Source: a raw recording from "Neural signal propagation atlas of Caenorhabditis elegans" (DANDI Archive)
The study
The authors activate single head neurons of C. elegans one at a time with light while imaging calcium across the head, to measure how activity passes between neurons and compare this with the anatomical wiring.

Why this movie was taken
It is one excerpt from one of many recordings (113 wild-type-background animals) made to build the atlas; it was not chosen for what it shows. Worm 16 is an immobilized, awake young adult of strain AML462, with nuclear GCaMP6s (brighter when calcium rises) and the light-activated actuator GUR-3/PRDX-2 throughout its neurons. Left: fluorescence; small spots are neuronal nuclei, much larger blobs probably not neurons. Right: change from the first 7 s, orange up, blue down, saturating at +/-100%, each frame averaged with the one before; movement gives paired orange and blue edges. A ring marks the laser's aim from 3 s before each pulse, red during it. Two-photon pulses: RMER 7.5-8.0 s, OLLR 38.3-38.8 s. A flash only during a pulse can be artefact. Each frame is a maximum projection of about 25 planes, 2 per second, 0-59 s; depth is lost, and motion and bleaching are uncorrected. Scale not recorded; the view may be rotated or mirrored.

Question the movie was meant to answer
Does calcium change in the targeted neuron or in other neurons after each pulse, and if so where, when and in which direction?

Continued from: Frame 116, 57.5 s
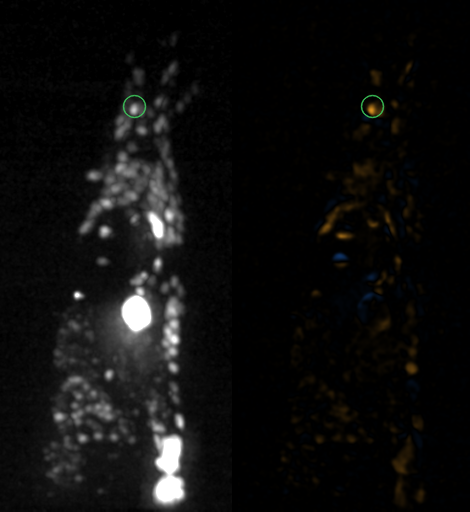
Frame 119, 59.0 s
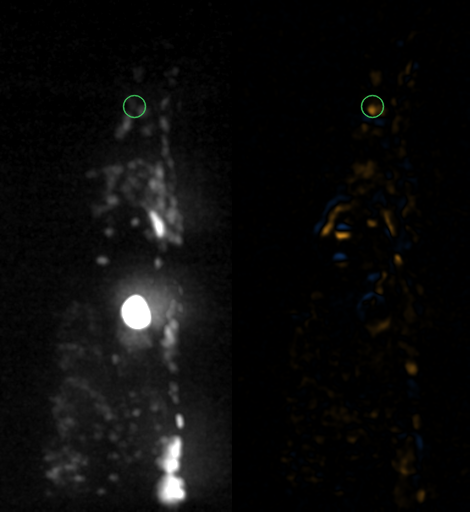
OLLR still holds raised calcium 20 seconds after its pulse, more than twice its starting level, although its gain is slightly weaker at 58.5–59 s and a faint loss returns behind it, so a small shift may contribute to that dip. Its absence from the current volume reflects the alternating scan, not a sudden calcium fall.

The tissue around the probable pharyngeal bulb is drawn in again at 58–58.5 s, then partly relaxes by 59 s. The elongated nucleus and its small neighbour brighten and fade with this pull, faster than nuclear GCaMP6s usually decays. I therefore put too much weight on calcium in that neighbour; movement clearly drives part of its signal. The probable ventral cord nucleus dims in one unusually dim volume and is bright again in the next, so its modest local rise is unproven but not refuted.

Overall, RMER and OLLR both raised calcium strongly, beginning about four and a half to six seconds after their pulses. That shared lag fits a slow response to the laser, but one trial each cannot prove it. One neuron behind the nerve-ring ganglia rose within half a second of RMER's pulse and others followed later; none can yet be called a partner of the driven cells.

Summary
Neurons in the worm's head ganglia signal through synapses, gap junctions and peptides, and nuclear GCaMP6s reports their calcium with a lag. Before stimulation, most nuclei stayed near baseline apart from flicker between alternating volumes. RMER, a head-muscle motor neuron, was driven at 7.5–8.0 s. One previously dark neuron behind the nerve-ring ganglia was about four times brighter by 8.5 s and faded over seven seconds. RMER itself rose from 12.5 s, peaked near three times baseline at 19.5 s, stayed above twice until 30 s and returned almost to rest by 54–58 s. A nucleus just in front, one on each flank and one nearer the nose rose with it. OLLR, a mechanosensory neuron, was driven at 38.3–38.8 s. It rose from about 44.5 s to about 2.5 times its starting level and stayed there to the end. Meanwhile, tissue around the probable pharyngeal bulb was repeatedly drawn in, probably by muscle, producing paired gains and losses. The probable ventral cord showed no sustained recruitment.

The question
Yes for both targets, upward and late: RMER from about 4.5 s after its pulse (12.5 s) and OLLR from about 6 s after (44.5 s). Both were among the largest changes in the head in the window six to nine seconds after their pulse. The delays rule out a laser flash, and targets in two other animals of this dataset also rose about four to eight seconds after their pulse (one in a third animal rose within a second), so a slow evoked response is plausible, though one trial cannot exclude network or spontaneous activity. Elsewhere, the neuron behind the nerve-ring ganglia rose within half a second of RMER's pulse. Cells beside RMER also rose, but one flank began at 9.5 s, before RMER, so spread from it is not shown. At least two nerve-ring neurons rose 1.6- to 2-fold between 40 and 48 s, one of them before OLLR. OLLR, nuclei just behind it and one isolated nucleus dimmed by a quarter to a third from about 20 s and later recovered; a depth shift could explain this, so inhibition is possible but not shown. Other losses paired with movement or coincided with dim volumes.

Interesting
1. One neuron behind the nerve-ring ganglia switched on just after RMER's pulse, well before RMER itself visibly rose. It could be a fast downstream or off-target response, or be linked to the twitch that began by 7.0 s; a smaller rise near 25–30 s shows it can also be active without a pulse. Confidence is high for the rise, low for the cause. Identify the cell, repeat the pulse, and use sham and off-target pulses.

2. RMER and its neighbours rose within a few seconds of each other, but one flank was back near baseline by 30 s while the flank toward the probable ventral cord stayed three- to fourfold up until about 35 s. Shared input followed by separate dynamics could explain this; RME neurons form gap junctions with each other and nearby cells [PMC5083064], which could contribute. Confidence is high for the divergence, low for the mechanism. Identify the cells and test gap-junction mutants.

3. Two broad gains behind the oval appeared about a second apart from 33.5 s, peaked at 35.5 s and mostly faded over the next four seconds. They may be intestinal calcium, but focus or gut movement could explain them. Confidence is low. Use a gut-specific calcium sensor with a calcium-independent reference.

